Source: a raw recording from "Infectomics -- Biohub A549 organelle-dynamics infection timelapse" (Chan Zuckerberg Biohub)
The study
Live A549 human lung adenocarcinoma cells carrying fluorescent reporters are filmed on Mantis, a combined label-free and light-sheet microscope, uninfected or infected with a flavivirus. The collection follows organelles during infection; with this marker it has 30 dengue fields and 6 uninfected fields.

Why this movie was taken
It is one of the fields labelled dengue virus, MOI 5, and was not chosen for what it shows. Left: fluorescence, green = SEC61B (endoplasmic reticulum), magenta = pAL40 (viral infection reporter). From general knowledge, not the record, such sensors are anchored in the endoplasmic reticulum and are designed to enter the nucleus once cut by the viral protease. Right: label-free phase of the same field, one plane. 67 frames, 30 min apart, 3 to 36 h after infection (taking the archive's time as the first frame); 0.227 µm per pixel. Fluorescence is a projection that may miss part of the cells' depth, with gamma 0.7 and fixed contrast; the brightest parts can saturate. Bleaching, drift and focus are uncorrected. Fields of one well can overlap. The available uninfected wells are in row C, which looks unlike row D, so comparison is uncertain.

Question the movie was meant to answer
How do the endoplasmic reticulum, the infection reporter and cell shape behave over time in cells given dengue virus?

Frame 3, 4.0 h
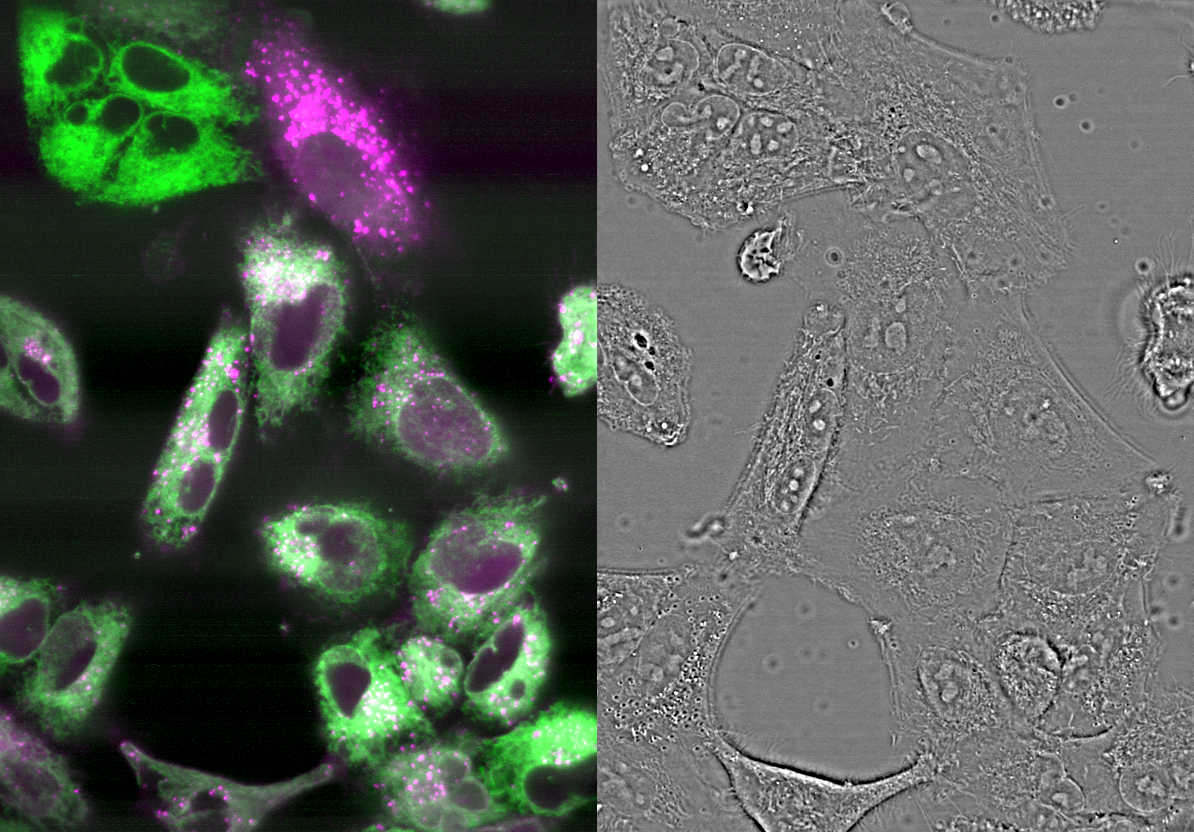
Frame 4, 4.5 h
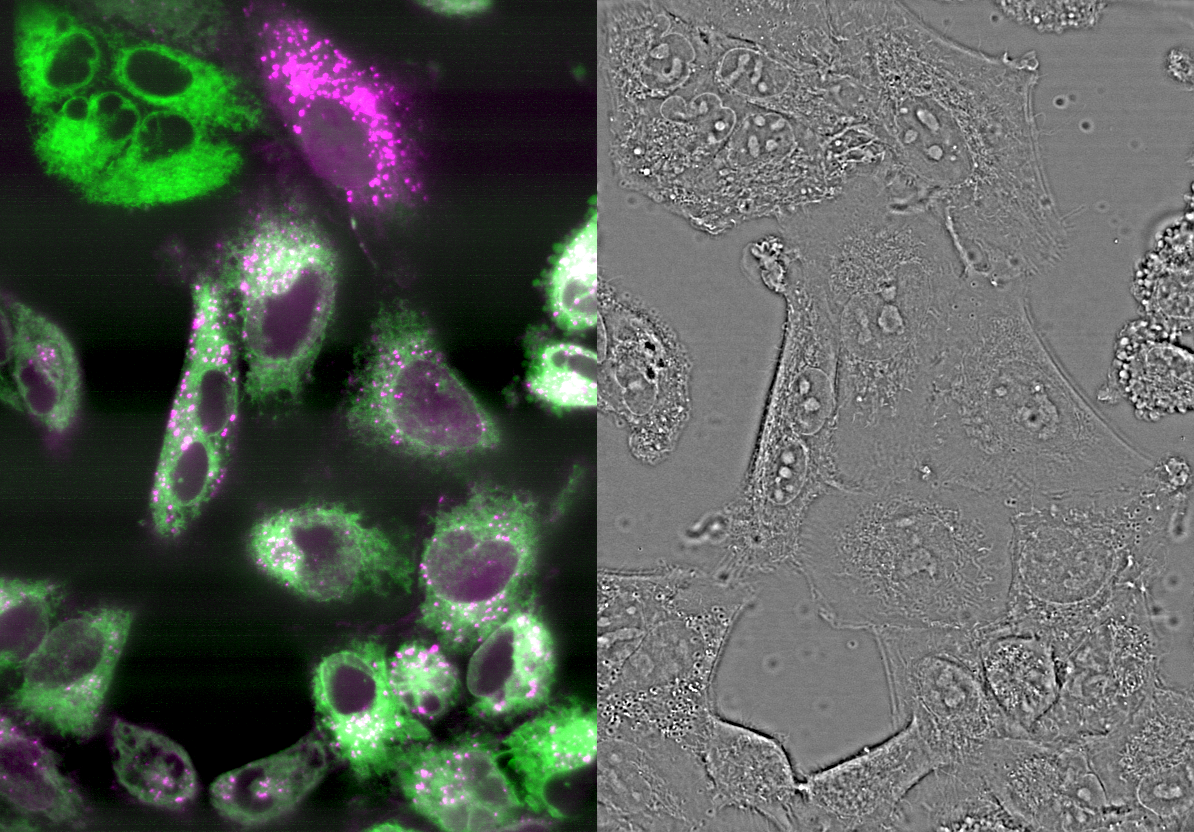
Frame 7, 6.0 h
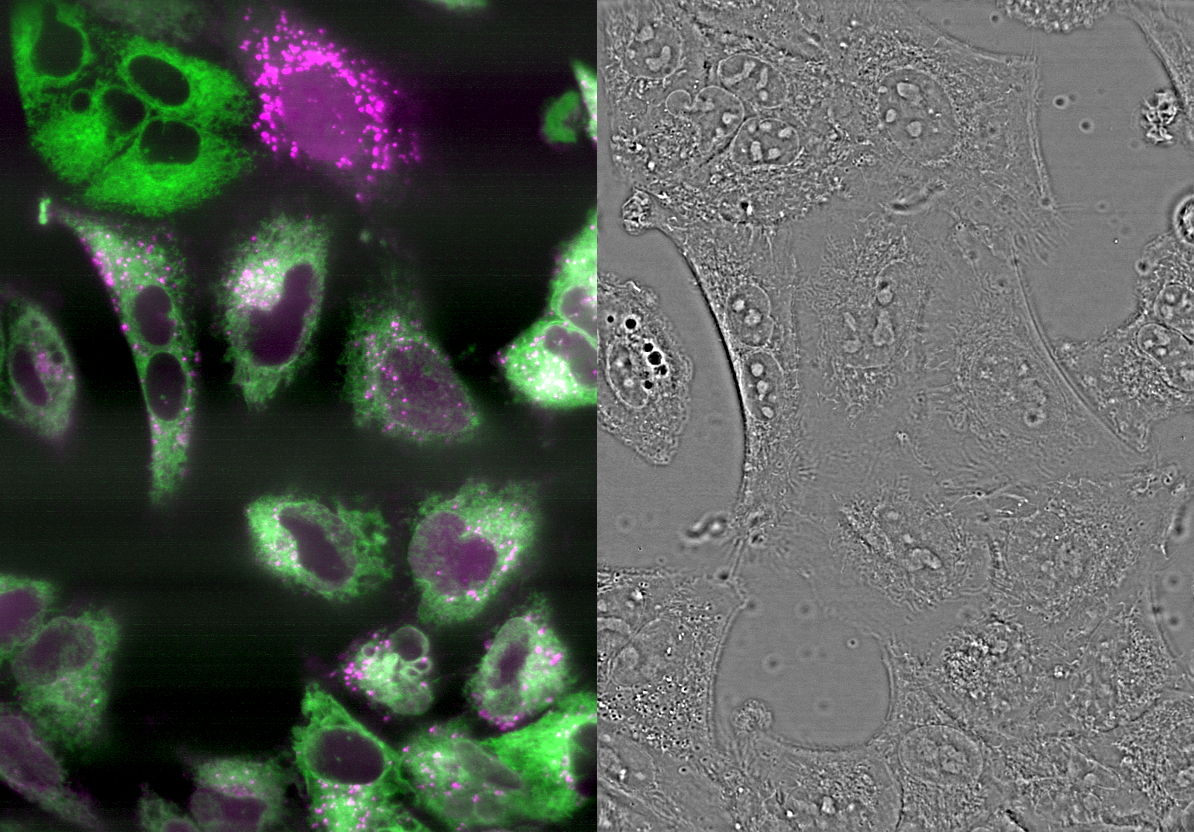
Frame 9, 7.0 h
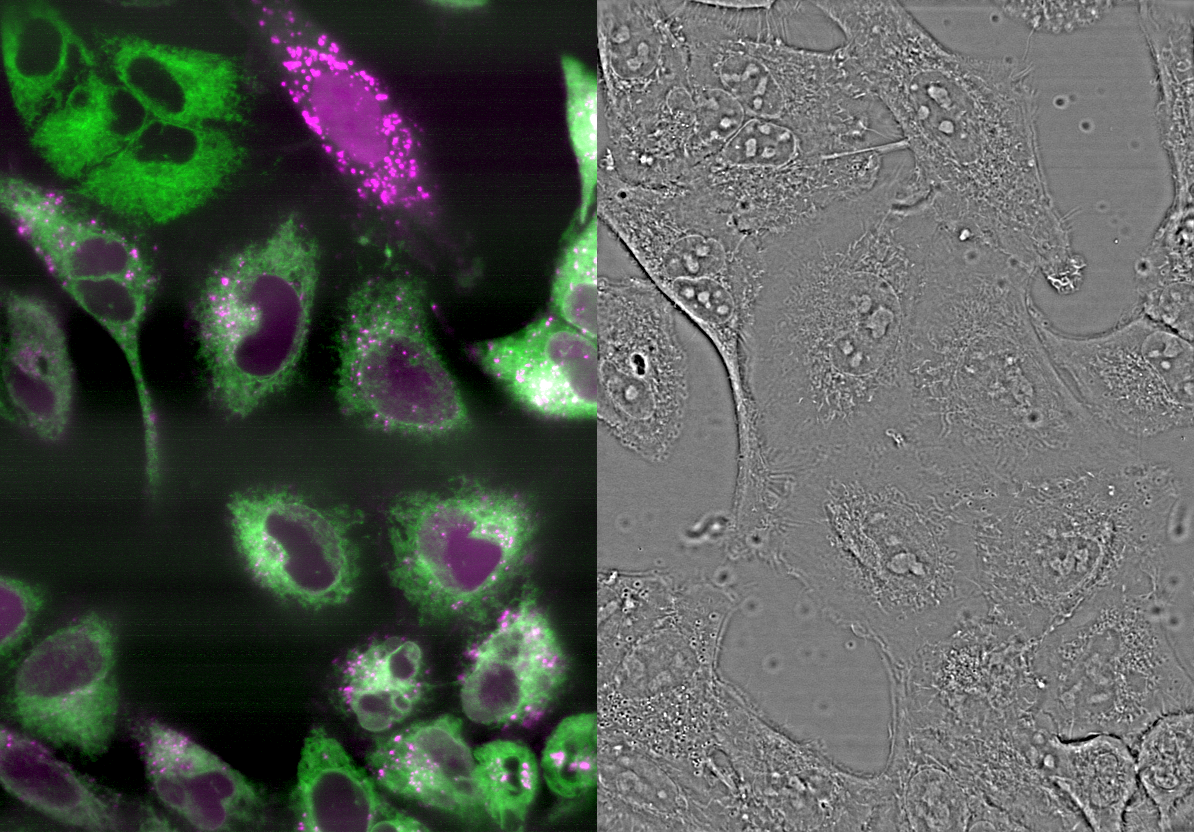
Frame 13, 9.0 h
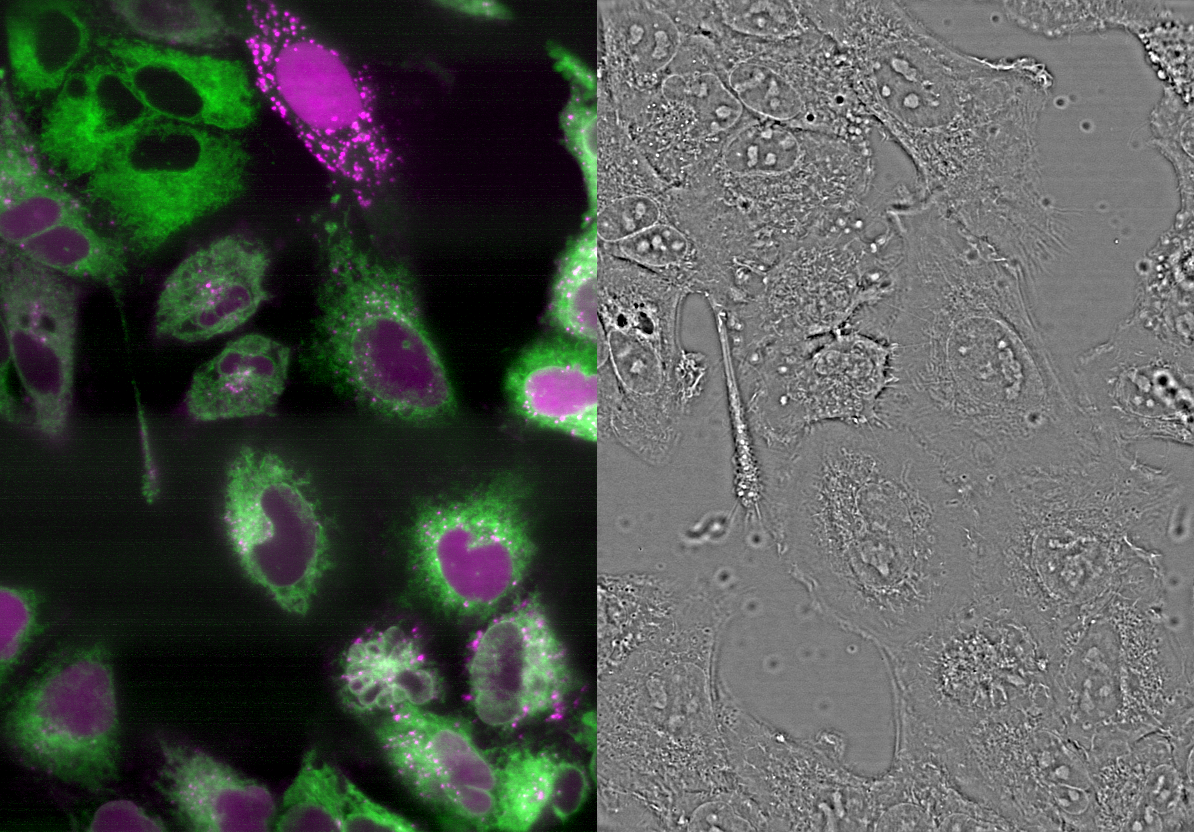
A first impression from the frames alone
A many-compartment nucleus appears to coalesce into one nucleus, then becomes sensor-positive. Seen: several dark, SEC61B-bounded compartments after the cell flattens (about 4-5 h) multiply to a rosette by 9 h, join into a connected irregular space by 12.5-16 h, form one elongated body by 21.5 h and a notched oval with nucleolus-like bodies by 24.5 h. That body gains sensor from 26 h with no visible mitosis. Established: micronucleated or karyomere-like nuclei can follow faulty mitotic exit, and micronuclei often import poorly. Inference: separate or lobed nuclear compartments fuse or unfold during one interphase, and import or protease activity comes afterwards. Consolidation of this extent in interphase would be unusual. The alternative is a single deeply lobed nucleus that relaxes, with ER vacuoles adding to the count.

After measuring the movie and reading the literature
A rosette-shaped nucleus becomes one oval nucleus
In one cell given dengue virus, a nucleus that looked split into many small rooms around a central knot of endoplasmic reticulum came to look like one nearly oval nucleus over about 17 hours without a visible division, and later filled with the infection reporter.

The tests that would settle this finding, DNA, lamin and a 3D view of the chambers, cannot be run here. What follows is one cell in one of six movies.

The cell starts as a single round, raised cell and spreads by 4.5-5 h. Its nucleus then looks like a flower: dark chambers, outlined by SEC61B, around a central knot of ER and sensor puncta. It is seen in consecutive frames and both fluorescence channels. I estimate 7-10 chambers by eye; segmentation finds 3-7, with known errors. Multiplication up to 9 h cannot be told, because the rosette turns.

Between 9.5 and 12 h the knot moves aside and two large chambers become one scalloped bar: 42 and 29 µm2 at 11.5 h, one of 58 µm2 at 12 h. Solidity goes from 0.62-0.70 at 12-14 h to 0.92-0.95 at 25-28 h, with setbacks (two parts again at 18 h). Two nucleolus-like bodies then show in phase. No division intervenes. Some satellites do not join: one seems to turn into a bright SEC61B-filled spot, perhaps a collapsed micronucleus (inference), and one small body remains.

Nuclear reporter signal is 0.10-0.175 early, where ER haze contributes, falls to about 0.06 by 21-25 h, and rises from 26 h to 0.37. That order does not show cause. A cleft nucleus just below is clearly positive by about 10.5 h, against import failure from shape alone; but the other late neighbour had small round bodies of its own, so the comparison is weak.

I favour a deeply lobed nucleus, plus a few micronuclei, relaxing in interphase (55%, inferred). A C4 cell without nuclear sensor shows SEC61B lines that thin and withdraw inside one outline. Against: of four many-chambered cells followed by eye, only two ended single. A D4 daughter looked single and then lobed again, and another D4 cell stayed three-nucleate. The projection, with 30 min steps, could therefore produce some of the apparent merging (15%); it is less likely to produce a body that stays single from f39 to the end. Fusion of separate nuclei (about 20%) is not excluded. Whether dengue matters is untested; the controls viewed are too sparse.

The nearest paper opened is PMC7072206: ring-shaped nuclei around centrosomes after disturbed mitotic exit. What remains is the recovery course in one cell, for which I found no report in a search of titles and abstracts. The record has no paper. DNA and lamin markers in 3D at 5 min intervals would decide it.

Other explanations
1. Separate micronuclei or karyomeres fuse in interphase: about 20%. For: complete-looking septa at f5-13; persistent satellites. Against: no septum rupture is resolved at 30 min; C4 is better explained by folds; the three-nucleate D4 cell did not merge. An untested mixture with lobes is possible.

2. Projection, rotation or focus makes a stable lobed nucleus seem to merge: about 15%. For: the rosette turns; two parts reappear at f31; the D4 daughter looked single and then lobed again. Against: from f39 to f67 the body stays single at every frame viewed, with its nucleoli in phase.

3. ER vacuoles around an ordinary nucleus outside the projected depth: about 10%. For: no DNA marker. Against: chambers join continuously into the body that holds nucleolus-like structures. The smallest chambers may be vacuoles.

4. Delayed import by the abnormal nucleus explains the late sensor (separate question): 15-20%. For: the rise follows rounding, and the late right-hand neighbour also had small round bodies at f2-3 and f22-34, so it is not a clean normal control. Against: the cleft nucleus just below is clearly positive by about 10.5 h (red 0.40, green 0.11). Its earlier values (f9-14) have high green and are confounded. The right-hand neighbour's red was 0.08-0.22 at f5-15, with high green, before 0.067 at f26, 0.21 at f34 and 0.34 at f38. Satellites at f25-34 have red 0.10-0.16 against 0.05-0.09 in the main body, opposite to poor satellite import, but green is mostly raised too, so this decides nothing.

5. Dengue causes the shape: not tested. Lobed by 4.5-5 h; lobed nuclei exist at f1 in D4, D2 and C4.

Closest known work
Nearest: PMC7072206 (opened, passages). Excess TPX2 in RPE-1 leaves stable microtubules at mitotic exit and daughters with doughnut-shaped nuclei, often with centrosomes inside, plus some micro- or multinucleated cells. Same: nucleus arranged around a centre. Differs: induced, ring rather than many chambers, division seen; recovery to an oval in one interphase is not described in the passages read. What is left as new: a time course of one many-chambered nucleus becoming single, in one cell.

PMC4350100 (opened, passages): YB-1 loss gives lobulated nuclei after microtubule mislocalisation; low nocodazole improves this across a population. No single-nucleus consolidation in the passages read.

PMC7502055 (opened, passages): most HeLa micronuclei persist; a minority reincorporate during mitosis. Here much of the structure unifies with no mitosis seen.

PMC8765745 (opened, passages): paclitaxel makes micronuclei or lobules; the opposite direction.

PMC13327547 and PMC4562906 (not opened; abstracts): progerin nuclear remodelling; multinucleation after failed mitosis. PMC5374399 (not opened): haploid Drosophila embryo nuclei can fuse; different system.

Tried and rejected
Automatic basin counting (a first version failed): shows the change to one body, but misses pale chambers and includes background, so neither the count nor the total area is a conserved-volume test.

Automatic brightest-nucleus tracking for onset: jumped between cells; rejected for hand-placed discs and the segmented main body.

Satellite against main-body red as import evidence: rejected, green is mostly raised too.

The D4 daughter as a repeat: withdrawn, it looks lobed again at f26 and f29.

Whether the right-hand neighbour is a sister: both spread at 3-5 h, no division seen; open.

Ten literature searches, only a check joining dengue and nuclear shape; it found no dengue report of this. Searches match titles and abstracts only.

